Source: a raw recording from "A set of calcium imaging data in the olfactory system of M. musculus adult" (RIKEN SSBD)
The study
The authors use in vivo two-photon GCaMP imaging in adult mice to record sensory neuron cell bodies, their axon terminals in olfactory bulb glomeruli, and mitral/tufted cell dendrites and cell bodies. They compare activity during nasal airflow and during odors.

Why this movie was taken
It is one of a series of repeated trials at several airflow rates (files for 50, 100, 200 and 300 are listed, probably mL/min) in the field "anterior3"; this is trial 2 at rate 300. It shows mitral/tufted cell dendrites in glomeruli; the GCaMP variant is not recorded. Both panels show the same 509 x 509 µm field (1.99 µm per pixel). Left: fluorescence in gray, fixed contrast, lightly smoothed. Right: dF/F against the mean of 0-9 s, blurred by 4 µm: black no change, red +30%, yellow +80%, white +150% or more, blue -25%, cyan -50%. There are 104 frames, 0.429 s apart, from 0.0 to 44.2 s, each a 3-frame running mean. Airflow times are not recorded; onset at about 13 s is only inferred from sampled trials of the series, and the end is unknown. Motion and bleaching are uncorrected. Sniffs cannot be resolved, and fast flicker or banding may be aliasing. The trial was not selected for what it shows and may be uneventful.

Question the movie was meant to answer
Does mitral/tufted dendrite fluorescence change during nasal airflow at this rate, and if so where, when and in which direction?

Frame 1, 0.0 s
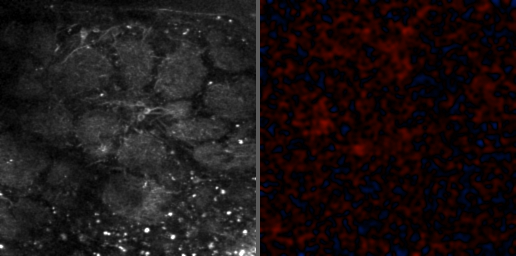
The rounded, faintly glowing territories are glomeruli, each filled by the apical dendritic tufts of mitral and tufted cells, whose GCaMP reports dendritic calcium. About fifteen are packed side by side, and the dark gaps are periglomerular space, where unlabelled juxtaglomerular cells probably lie. Brighter thin processes cross these gaps and fan into neighbouring tufts, as expected of labelled dendrites. The compact bright puncta crowding one edge of the field cannot be identified from one frame; they could be autofluorescent or cut processes.

From other work, sensory neurons expressing the same odorant receptor converge on one or two glomeruli per bulb half and release glutamate onto these tufts, while local interneurons inhibit both the sensory terminals and the tufts. Sensory neurons are also sensitive to air pressure (PMC8007577), so airflow without added odor can drive glomeruli. Tuft calcium could therefore rise with excitation, or fall where inhibition outweighs tonic, breathing-linked input.

For now the dendrites appear close to rest. The tufts glow evenly and dimly, but nearly three quarters of the field sits slightly above the baseline mean, by about 2% on average. Two central tufts stand out only modestly, at about 6%. This could be breathing-driven activity or noise, but so general an excess fits a field-wide change at the start of scanning better than local activity.

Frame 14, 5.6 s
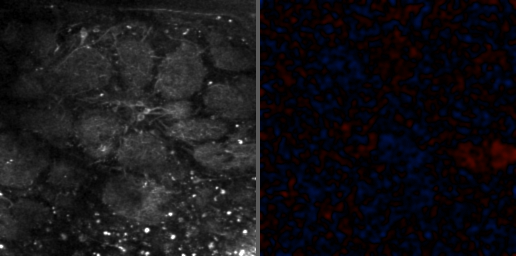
The mitral/tufted tufts in one glomerulus at the field's edge, or in two abutting ones, briefly take up a little calcium while most of the field stays near baseline. The rise averages only about 3-5%, with spots near 9%, but it fills the glomerular outline in two lobes. Other tufts at the same height across the field do not follow it, which makes noise or a shift in focus less likely. It appears at 4.7 s and lasts three frames; with a three-frame mean, that is what a single scan at about 5.1 s would produce, with a true size nearer 15%.

This precedes the inferred airflow onset, so it is probably spontaneous or breathing-linked: a burst of sensory input, or firing shared among sister cells, which in other work are coupled through gap junctions and glutamate spillover within a glomerulus. The dip of about 2% over a central glomerulus could reflect lateral inhibition, but it is too small to count.

The central patches at 0.0 s now look like part of a field-wide elevation that was gone by 0.9 s. Several other trials of this field also start slightly bright and settle within about 2 s, so a start-of-scan change such as early bleaching is likelier than a shared brain state.

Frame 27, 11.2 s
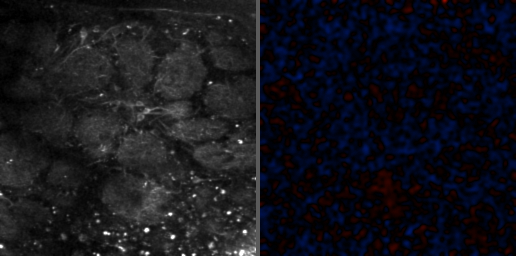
The dendritic tufts give only brief, weak calcium rises that move between glomeruli, with no sustained response before the inferred airflow onset. The edge glomerulus is already back to baseline at 6.0 s, when a small glomerulus beside the centre and parts of two tufts on the other side rise together by about 3-4% at the same scan height. This too lasts three frames, so it belongs to a single scan near 6.4 s. At 9.4 s some upper glomeruli are raised by about 2%, and by 10.3 to 11.2 s only part of the large lower glomerulus remains faintly so.

No known circuit would switch on a straight strip across unrelated glomeruli. The small glomerulus brightens over its whole height, which would fit breathing-locked excitation. In the central tuft, however, the rows just below the strip, scanned only milliseconds later, are near baseline, and GCaMP cannot turn off that fast. A brief movement or optical flicker is therefore at least as likely. The edge event at 5.6 s filled its own outline, so this strip does not by itself undo that reading.

Most tufts now sit about 1-3% below baseline, probably from drift or a short lull in breathing-linked drive; glomerulus-specific inhibition would be patchier.

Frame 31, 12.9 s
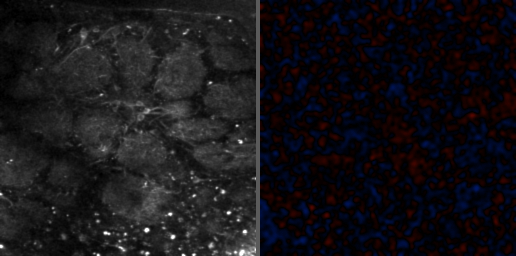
The mitral/tufted tufts have come back from their slight dip to around baseline, and no glomerulus yet shows a sustained response. The lift spreads across most of the field between 11.6 and 12.4 s. Bleaching does not reverse, so it is unlikely to explain the dip noted at 11.2 s. A lull in breathing-linked drive, followed by its return, fits better, though a small focus shift that recovered could look the same.

The clearest local change is in an edge glomerulus beside the centre, where tuft calcium rises faintly along its lower border at 12.0 s, spreads into the tuft at 12.4 s and is weakening by 12.9 s. Part of the large lower glomerulus stays raised until 12.4 s, then fades. Both are probably brief spontaneous or breathing-driven input, no larger than earlier transients.

With airflow inferred to start at about 13 s, I would not call these early airflow responses; the tufts appear to enter that period near their resting calcium level.

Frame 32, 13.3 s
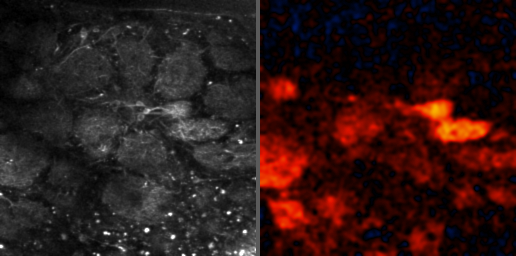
Mitral/tufted tufts in several glomeruli are now taking up calcium together, the first response clearly larger than the earlier transients. Within one frame, two adjoining small glomeruli beside the centre reach roughly 50% on average, and the dendrite entering one of them brightens too. Glomeruli at the opposite edge rise by about 25-30%, a central one by about 17%, while some neighbours barely change. These differences follow glomerular outlines, and the compact puncta do not brighten with them, so calcium entry fits better than a focus shift.

The same glomeruli begin to rise in this same frame in five other trials of this field, at flow rates from 50 to 300, so the response is locked to the trial's timetable and is not spontaneous. Airflow is probably driving sensory neurons, through pressure or traces of odor, and their glutamate is depolarizing the tufts; different receptor types would explain the uneven strength.

The upper glomeruli remain near baseline, but I would not call them unresponsive: the rise begins partway down the field, as expected if their lines were scanned just before it started. The three-frame mean pulls the onset forward, so input probably began nearer 13.7-13.9 s, and it understates the early size.

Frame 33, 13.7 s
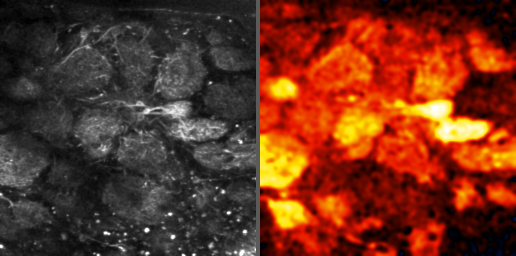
The mitral/tufted tufts are now responding across most of the field. Calcium in the glomeruli that led grows about two-and-a-half- to fourfold: the two adjoining small ones reach about 120-130%, the central glomerulus about 65%, and those at the opposite edge about 75-85%. A three-frame mean would turn a pure step into a doubling, so growth beyond that means the tufts were still gaining calcium in the second scan, or that the first scan caught only the start of the rise.

The upper glomeruli have joined at about 30-50%, supporting the idea that their lines were scanned just before the response began, rather than a slow spread of excitation between glomeruli.

The unevenness now looks biological. One edge glomerulus and the large lower one reach only about 12-15% between strongly responding neighbours. Probably their sensory neurons are less sensitive to this airflow, or local inhibition offsets the input; no tuft clearly falls below baseline.

The dendrite entering the strongest glomerulus brightens along its length, consistent with spikes or depolarization spreading beyond the tuft. The weaker lift between glomeruli is probably crossing dendrites and out-of-focus tufts.

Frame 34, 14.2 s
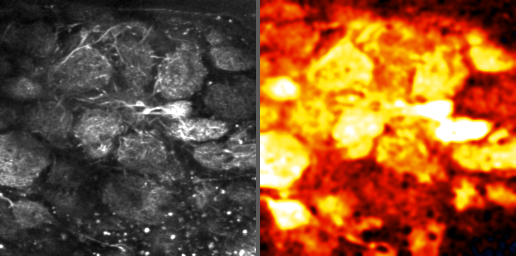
The mitral/tufted tufts are still gaining calcium almost everywhere, and the glomeruli largely keep their rank order. The two adjoining leaders have reached the 150% display limit, so their growth can no longer be read. The central glomerulus and those at the opposite edge reach roughly 120-135%, and the upper ones about 60-95%. The central and large opposite-edge glomeruli have climbed by nearly equal steps of about 45-50% over the last two frames, which is what a three-frame mean makes of an abrupt jump, so sensory input probably reached full strength within about one or two scans, rather than building up slowly.

The stable ranking suggests that each glomerulus has its own sensitivity to this airflow, set by its sensory neurons and local inhibition. I would soften my 13.7 s description of the weak edge glomerulus: it now rises patchily to nearly 30%, and the large lower one to about 25%. That could be weak input or out-of-focus neuropil.

The dendrite entering the strongest tuft brightens further, while the puncta-rich corner stays near baseline, which argues against a field-wide optical change.

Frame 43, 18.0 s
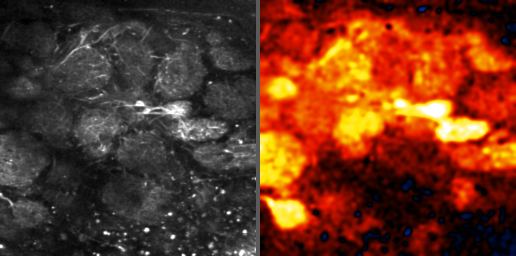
The mitral/tufted tufts have peaked and are splitting into sustained and transient responders. Calcium crests at 14.6-15.0 s, when the central glomerulus averages about 140% and the upper group 85-130%, then declines at different rates. The two leaders and the dendrite entering one of them still hold roughly 120-150% at 18.0 s. The central glomerulus eases to about 70%, and the upper ones to 30-65%. The glomerulus just below the leaders, which had reached about 75%, loses half of that by 15.4 s, is near 20% at 16.3 s and then lingers at about 15%; the large lower one drops below 10%. From 17.2 to 18.0 s several strong tufts stop falling or edge back up by a few percent, so input has not ceased.

A shared GCaMP decay or bleaching would not sort glomeruli this way. Sensory adaptation, or inhibition of terminals and tufts by local interneurons, probably cuts the input to different degrees. With odors, much of the fading of glomerular responses has been traced to adaptation in the sensory neurons themselves (PMC4585128).

The weak edge glomerulus peaks near 48% and still holds about 28% while neighbours fall, so weak input of its own now seems likelier than out-of-focus signal. The few negative specks in the lower field are too small to count as suppression.

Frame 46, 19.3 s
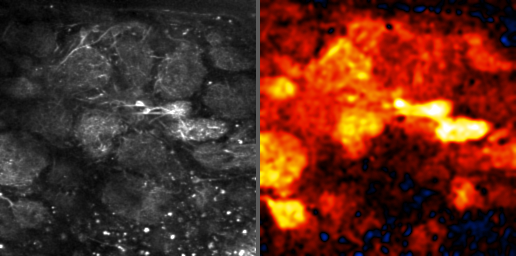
The mitral/tufted tufts go on separating into sustained and fading responders, with no new activation. The two leaders still average roughly 120%, and the bright dendrite entering one of them about 140%. The lower opposite-edge glomeruli and the central one lose about a fifth or less, reaching about 60-80%. The upper glomeruli fall more in proportion, to about 25-50%, and the glomerulus beside the leaders at the field's edge drops from about 50% to 30%. Sensory drive therefore probably persists, at least to the strongest glomeruli, while adaptation or local inhibition trims the rest; very slow calcium clearance in the leaders is less likely, but not excluded.

The weak edge glomerulus corrects my 18.0 s note: its nearly 30% roughly halves by 18.4 s and stays low through 19.3 s. So sharp a step despite the running mean suggests that a brief burst of input had just ended, rather than steady weak drive.

The puncta-rich corner is only marginally below its earlier level and shows no glomerular outlines, so drift or bleaching is likelier than inhibition.

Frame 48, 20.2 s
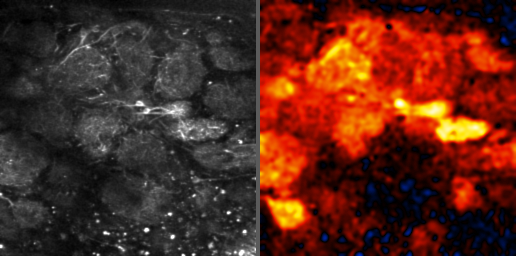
The mitral/tufted tufts that had held their calcium longest are now losing it. The two leaders ease from roughly 120% to 95%, and the central glomerulus and large opposite-edge one fall from about 60% to 45%. The upper glomeruli do not follow: they reached their own low at 19.3-19.7 s and are now edging back up, the one nearest the opposite edge to about 54%, so the central glomerulus no longer stands above it.

This split argues against a simple end of airflow, which should lower all tufts together. Two repeat trials at this rate show the same dip at the same moment, so it is locked to the trial's timetable and is not chance breathing. Uneven adaptation or presynaptic inhibition could produce it. A rhythmic drive near 2 Hz, sampled at 2.3 frames per second, would also appear as a slow swing that reaches lower scan lines later, which fits the upper tufts turning first.

Negative specks have gathered slightly in the large lower glomerulus, but it averages only about 1% below baseline. They could be weak inhibition, but I would not call it suppressed.

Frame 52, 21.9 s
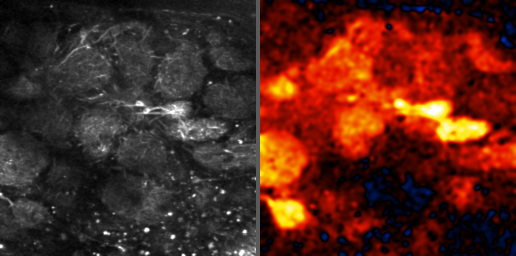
The mitral/tufted tufts with the strongest drive are regaining calcium, so the dip at 20.2 s was a fluctuation rather than the start of their decline. From 20.6 s the leader with the brightening dendrite climbs from about 95% back to about 120%, the lowest opposite-edge glomerulus from about 65% to 86%, and the large one above it from about 44% to 55%. The central glomerulus recovers slightly, to 50%, then slips. Passive GCaMP decay cannot produce such rises, so excitatory input must still be arriving.

The upper glomeruli run about a second ahead: they crest at 20.2-21.0 s and are already falling, the one nearest the opposite edge to about 41%. Their steady look at 20.2 s was therefore part of a swing of their own, rather than sparing. The same sequence appears in two repeat trials at this rate, so it is tied to the stimulus. Either the airflow drive itself is rhythmic and sampled unevenly down the scan, or adaptation and inhibition follow a reproducible course; uncontrolled breathing would not line up between trials.

The negative patches in the large lower glomerulus stay faint, averaging about 1%. Weak inhibition and drift both remain possible.

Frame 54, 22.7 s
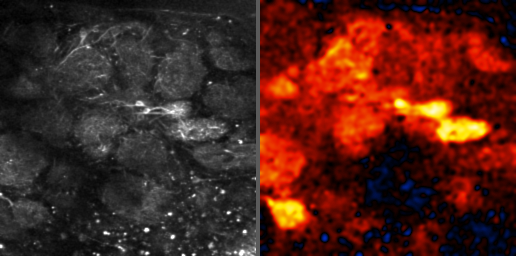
The mitral/tufted tufts through the middle of the field are losing calcium again, after the dip at 20.2 s. Over two frames the large opposite-edge glomerulus falls from about 55% to 35%, the small one above it from about 64% to 47%, and the central glomerulus from about 46% to 35%. The leader with the brightening dendrite slips from about 120% to 96%, while its partner and the lowest opposite-edge glomerulus lose less.

The upper glomeruli have already made the turn: they reach their own low at about 22.3 s and are level or edging up now. Two lows about 2.5 s apart, with the upper tufts turning first each time, fit a rhythmic input near 2 Hz that the frame rate turns into a slow swing and that reaches lower scan lines later. That makes scan timing a sufficient explanation for the split between upper and middle tufts, and weakens the idea that inhibition is sharpening the contrast between them.

The glomerulus just below the leaders, an early transient responder, is back within about 1% of baseline, with only scattered negative patches. I would not call it inhibited.

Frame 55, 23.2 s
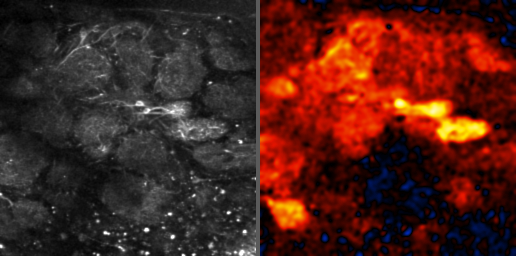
The mitral/tufted tufts of the lowest opposite-edge glomerulus now lose calcium clearly, joining the decline that the middle of the field began at 22.7 s. They fall from about 75% to 58%, along with the short process entering them, while the large glomerulus above eases to about 25% and the central one to about 31%. Both leaders slip but stay at 80-90%, so their excitatory input has probably not stopped. The upper glomeruli edge up by a few percent.

The later fall of the lowest tuft fits the general pattern, in which lower scan lines swing later. It also has variability of its own: in two repeat trials its rises and falls over these seconds come at different times, whereas the middle tufts repeat almost exactly. Probably some additional input to this glomerulus, spontaneous or breathing-driven, is not tied to the airflow.

The slightly negative patches below the leaders persist in the same places, but the tufts there still average about zero. That is too little to separate weak inhibition or lost tonic drive from drift.

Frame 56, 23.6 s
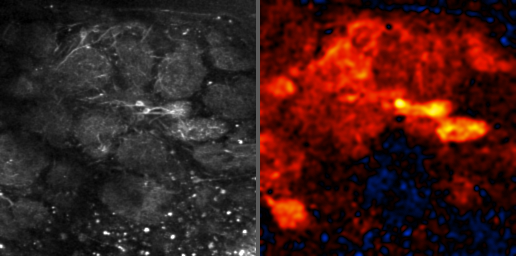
The mitral/tufted tufts are now losing calcium across all responding glomeruli, leaders included, and the fall that began at 22.7 s has outlasted the dip at 20.2 s. The leaders drop from about 88% to 70% and from 80% to 55%, the lowest opposite-edge glomerulus from about 58% to 42%, the small one higher on that edge to about 36%, and the central one to about 19%. The upper glomeruli, which had been edging up, now lose nearly a fifth.

Such a broad, continuing decline fits weakening sensory drive, and two repeat trials at this rate and one at 200 fall at the same moment. An externally timed event, most likely the end of airflow about 10 s after the response began, explains that better than adaptation or a lull in breathing. The bright spot on the dendrite entering one leader falls less, from about 115% to 100%. Its calcium load may be larger or slower to clear; continued input to those cells alone is less likely, since both leaders are falling.

The slightly negative patches below the leaders spread a little, averaging 1-3% below baseline, still without clear glomerular outlines.

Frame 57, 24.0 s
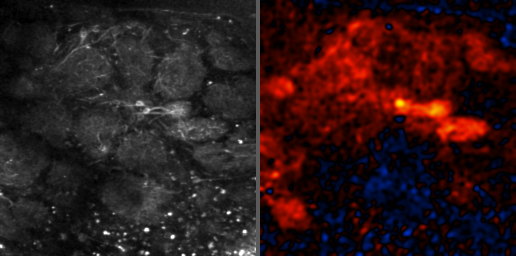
The mitral/tufted tufts are now losing calcium together, the upper glomeruli as steeply as the rest. Responders lose roughly a third to more than half in one frame: the leader with the brightening dendrite falls to about 47%, its partner to 32%, and the dendrite's bright spot also drops. The lowest opposite-edge glomerulus reaches about 21% and the upper ones about 7-20%. The central one is nearly at baseline.

Earlier declines sorted glomeruli; this one takes all of them within a frame, as expected if input has stopped and calcium and GCaMP are decaying. The same collapse comes at the same time in repeat trials at this rate and at 200, and even at 100 the one leader that still held calcium drops here. The end of airflow, at about 23.5-24 s, is therefore much likelier than adaptation or a breathing lull, although the flow itself is not recorded.

Slightly negative signal, about 3%, spreads through the large lower glomerulus and the one above it. As the shared positive signal fades, it may be uncovering a dip already present, from inhibition, lost tonic drive or drift.

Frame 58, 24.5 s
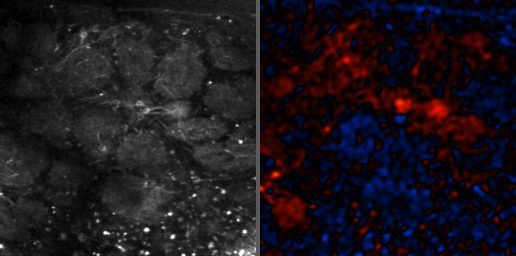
The mitral/tufted tufts are still clearing calcium nearly everywhere. The leader with the brightening dendrite halves to about 21%, its partner falls to about 8%, and the upper glomeruli are within about 8% of baseline. A second frame of steep, shared loss supports the idea that sensory input has ended, with calcium and GCaMP decay now setting the pace. The lowest opposite-edge glomerulus halves to about 11%, less than the loss in its neighbours, so the decline is not strictly proportional.

The central glomerulus, an early strong responder, now dips about 6% below baseline across much of its outline while glomeruli above it stay positive. Decay alone should stop at baseline, so rebound inhibition by local interneurons or lost tonic drive becomes more plausible here than in the vaguer lower patches.

A negative spot lies directly beside the dendrite's bright spot. The field has slid sideways by about half a micrometre since the baseline, enough to produce such pairs on thin, bright processes and to inflate that spot's remaining signal, but too little to lower a whole tuft.

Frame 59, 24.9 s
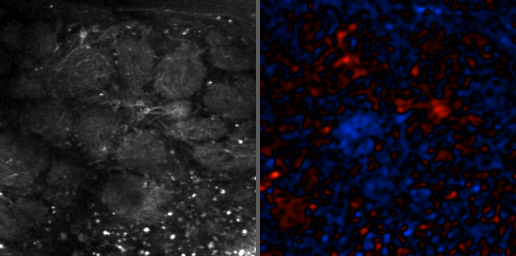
The mitral/tufted tufts have now returned to near resting calcium in most glomeruli, while those of the central glomerulus sink below it. The shared decay is nearly complete: the upper tufts keep only scattered residues, the lowest opposite-edge glomerulus is down to about 6%, and the leader with the brightening dendrite to about 14%. With no tuft re-excited, this further supports airflow having ended.

The central glomerulus deepens from about 6% to 10% below baseline, about 15% in places, and now fills most of its outline. Bleaching or general drift should affect neighbours similarly, yet they are only slightly and patchily negative. The same tuft also sinks below baseline at this time in repeat trials, though by less, about 4-6% at this rate. A real undershoot is therefore likely. Adapted sensory neurons may be releasing less tonic glutamate, or local interneurons may be inhibiting their terminals or the tufts; this movie cannot separate these. The tuft also began this trial about 7% brighter than in the repeats, so part of the extra depth may reflect a higher starting level.

The dendrite's bright spot fades but its negative neighbour persists, as the slight sideways slide would predict.

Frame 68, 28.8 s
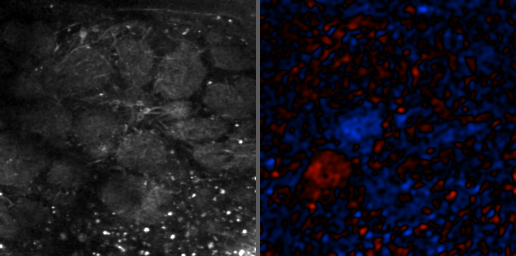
The mitral/tufted tufts of one small glomerulus, diagonally below the central one, are taking up calcium on their own about 4 s after the shared decline began. The rise is absent at 26.6 s, faint at 27.5 s, and by 28.3 to 28.8 s fills the glomerular outline at roughly 10%. Neighbours on the same scan lines stay near baseline, so this is not a slice of field-wide drive. The same glomerulus also rises alone, by about 5-14%, at this stage of two repeat trials at this rate, and more weakly after weaker flows. That makes chance spontaneous input unlikely: it is probably a delayed consequence of the airflow response or of its ending, such as release from inhibition or late sensory input.

The central tuft stays about 10-11% below baseline for the whole interval. Persistence within one outline, and its recurrence across trials, favour a real undershoot, probably reduced tonic input or lingering inhibition. The leaders' and lowest opposite-edge glomerulus's residues fade by about 27 s without re-excitation, further supporting the end of airflow drive.

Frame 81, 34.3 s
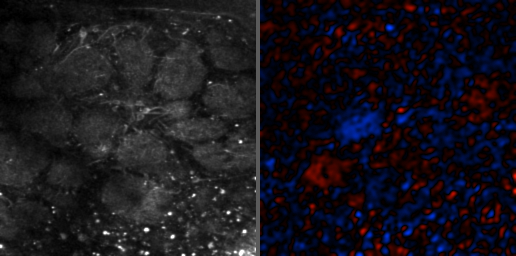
The mitral/tufted tufts have settled into an uneven state after the response: two near-neighbour glomeruli hold opposite offsets for more than five seconds. The small glomerulus below the central one stays about 7-12% above baseline, wavering but never returning to it. GCaMP would normally decay faster than this, so calcium entry is probably continuing. Prolonged excitation or lasting release from inhibition fits better than one burst, and because a similar elevation follows airflow in repeat trials, it looks like an after-effect of the stimulus.

The central tuft remains about 9-10% below baseline with little recovery, consistent with prolonged loss of tonic input or sustained inhibition. The two offsets began about 3 s apart, so one focus shift is unlikely to explain both, though this does not show that one glomerulus inhibits the other.

Upper tufts rise weakly, by up to 5%, around 30 to 32.6 s and fade by 33.5 s, while an edge glomerulus is raised by about 5% at 30.5 and 34.3 s. These resemble the pre-airflow fluctuations, probably breathing-linked, rather than renewed airflow drive.

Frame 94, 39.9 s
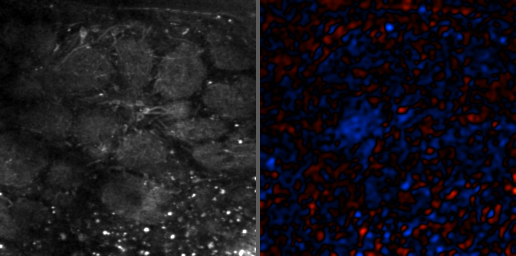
The mitral/tufted tufts of the small glomerulus below the central one are losing their extra calcium: their elevation was a bout of roughly 8 s, not a new resting state. They hold about 6-8% until 35.2 s, drop close to baseline by 36.0 s, and lift to only about 4% at 36.9 s before returning to baseline at 37.8 s. The fall takes about a second, as expected when excitation simply stops and GCaMP decays; the small rebound is little more than the fluctuations seen before airflow, so I would not read it as a second burst.

The central tuft stays about 9% below baseline, now for some 15 s. It does not recover as its neighbour falls, so the two offsets are probably not a reciprocal inhibitory pair. So long an undershoot fits reduced tonic sensory drive or lasting inhibition, but a local focus change is still possible.

An edge glomerulus rises faintly again at 39.1 s, by about 4%, and fades by 39.9 s, probably from spontaneous or breathing-linked input. No broad response returns, so airflow drive still appears to be over.

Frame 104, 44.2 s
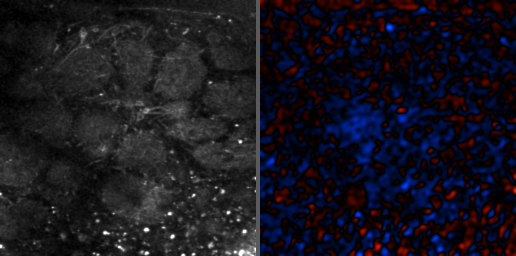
The mitral/tufted tufts end the recording near rest, with no return of the broad response and no clear second bout in the small glomerulus below the central one. The central tuft is still about 9% below baseline, recovered by only a percent or two since its deepest point. About 20 s of undershoot, twice the length of the response, far outlasts GCaMP decay and suggests lasting loss of tonic sensory drive or sustained inhibition. In two repeat trials the same tuft undershoots by about 6% and creeps back to about 4-5%. It ends at nearly the same brightness in all three trials but began this one about 7% brighter, so part of the depth here may be an elevated starting level wearing off.

The paired positive and negative spots on the nearby dendrite persist; a sideways slide of nearly 1 µm by now accounts for them, but not for a whole tuft dimming. A local focus change remains possible.

Tufts around the former leaders lift by only 1-2% at 42.9-43.3 s and fade by 44.2 s, like the earlier fluctuations.

Over the trial, then, tuft calcium rose in most glomeruli for about 10 s, unevenly and almost certainly with airflow; the one clear lasting decrease followed afterward, in an early strong responder.

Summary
Each glomerulus pools sensory neurons carrying one receptor type. Their glutamate excites mitral/tufted tufts, and local interneurons restrain both; GCaMP reports the resulting tuft calcium. Until about 13 s the tufts rested, with weak transients of a few percent, some probably breathing-linked.

At 13.3 s calcium rose in several glomeruli, spreading across most of the field by 13.7 s and cresting near 14.6-15.0 s. Two adjoining small glomeruli, and the dendrite entering one, exceeded 150%. Tufts then diverged: some fell to about 20% or less by 16.3 s, while the leaders stayed near 80-120% or more until about 23 s, probably reflecting uneven adaptation or inhibition. The dip and recovery at 20.2-21.9 s show that input was still arriving; upper tufts made the same swing about a second earlier, and repeat trials reproduce it.

From 23.6 to 24.9 s nearly all tufts lost calcium together, as expected if airflow had stopped. The central tuft fell below baseline and stayed there to 44.2 s, and one small glomerulus was active alone, at about 10%, from about 27.5 to 35 s.

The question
Yes: tuft fluorescence rises in most glomeruli from 13.3 s, as 13.7 s shows, and remains high in the strongest at 21.9 s. Peaks range from about 30-50% in the weakest tufts to over 150% in the leaders. The rise is largely gone by 24.5-24.9 s.

Decreases are weaker: the large lower glomerulus drifts 1-4% below baseline late in the response and during its decay (21.9-24.5 s), and the central tuft falls about 10% below baseline afterward (24.9 to 44.2 s). Sideways drift stays below about 1 µm and cannot explain the central dip; a focus change is not excluded.

Flow times are unrecorded, but five other trials of this field, at rates 50 to 300, begin to rise in the same frame, and those at 200 and 300 collapse at the same time. The response is therefore stimulus-locked and almost certainly driven by airflow. The early peak differs little between rates, but it fades within about 5-6 s at 50 and is better sustained at 200 and 300, judging from one trial at each lower rate. Pressure and trace odor cannot be separated.

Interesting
First, the central tuft responds strongly, then stays about 10% below baseline for about 20 s. Repeats at this rate show a smaller dip, about 6% with slow recovery, and this trial began with that tuft about 7% brighter. I am fairly confident of a response-related undershoot, less so of its full depth or its cause, which could be lost tonic sensory drive or lasting inhibition. Imaging with a calcium-independent marker, then of sensory terminals and under GABA-B blockade, would test it.

Second, glomeruli separate into transient and sustained responders, with nearly the same time courses in repeat trials. Initial strength does not fully predict persistence, since the central tuft fades more than similarly strong neighbours. This suggests glomerulus-specific adaptation or inhibition. I am confident of the difference, not its cause. Comparing terminals with tufts, with and without inhibition blocked, would help.

Third, the small glomerulus below the central one becomes active alone, about 4 s after the shared decline began. It does so, at about 5-14%, in all the trials compared, and earlier after weaker flows, so chance spontaneous input is unlikely. It could be a true off-response, disinhibition or delayed input. Varying airflow duration while recording breathing would show whether it follows flow offset or the fading of its neighbours.

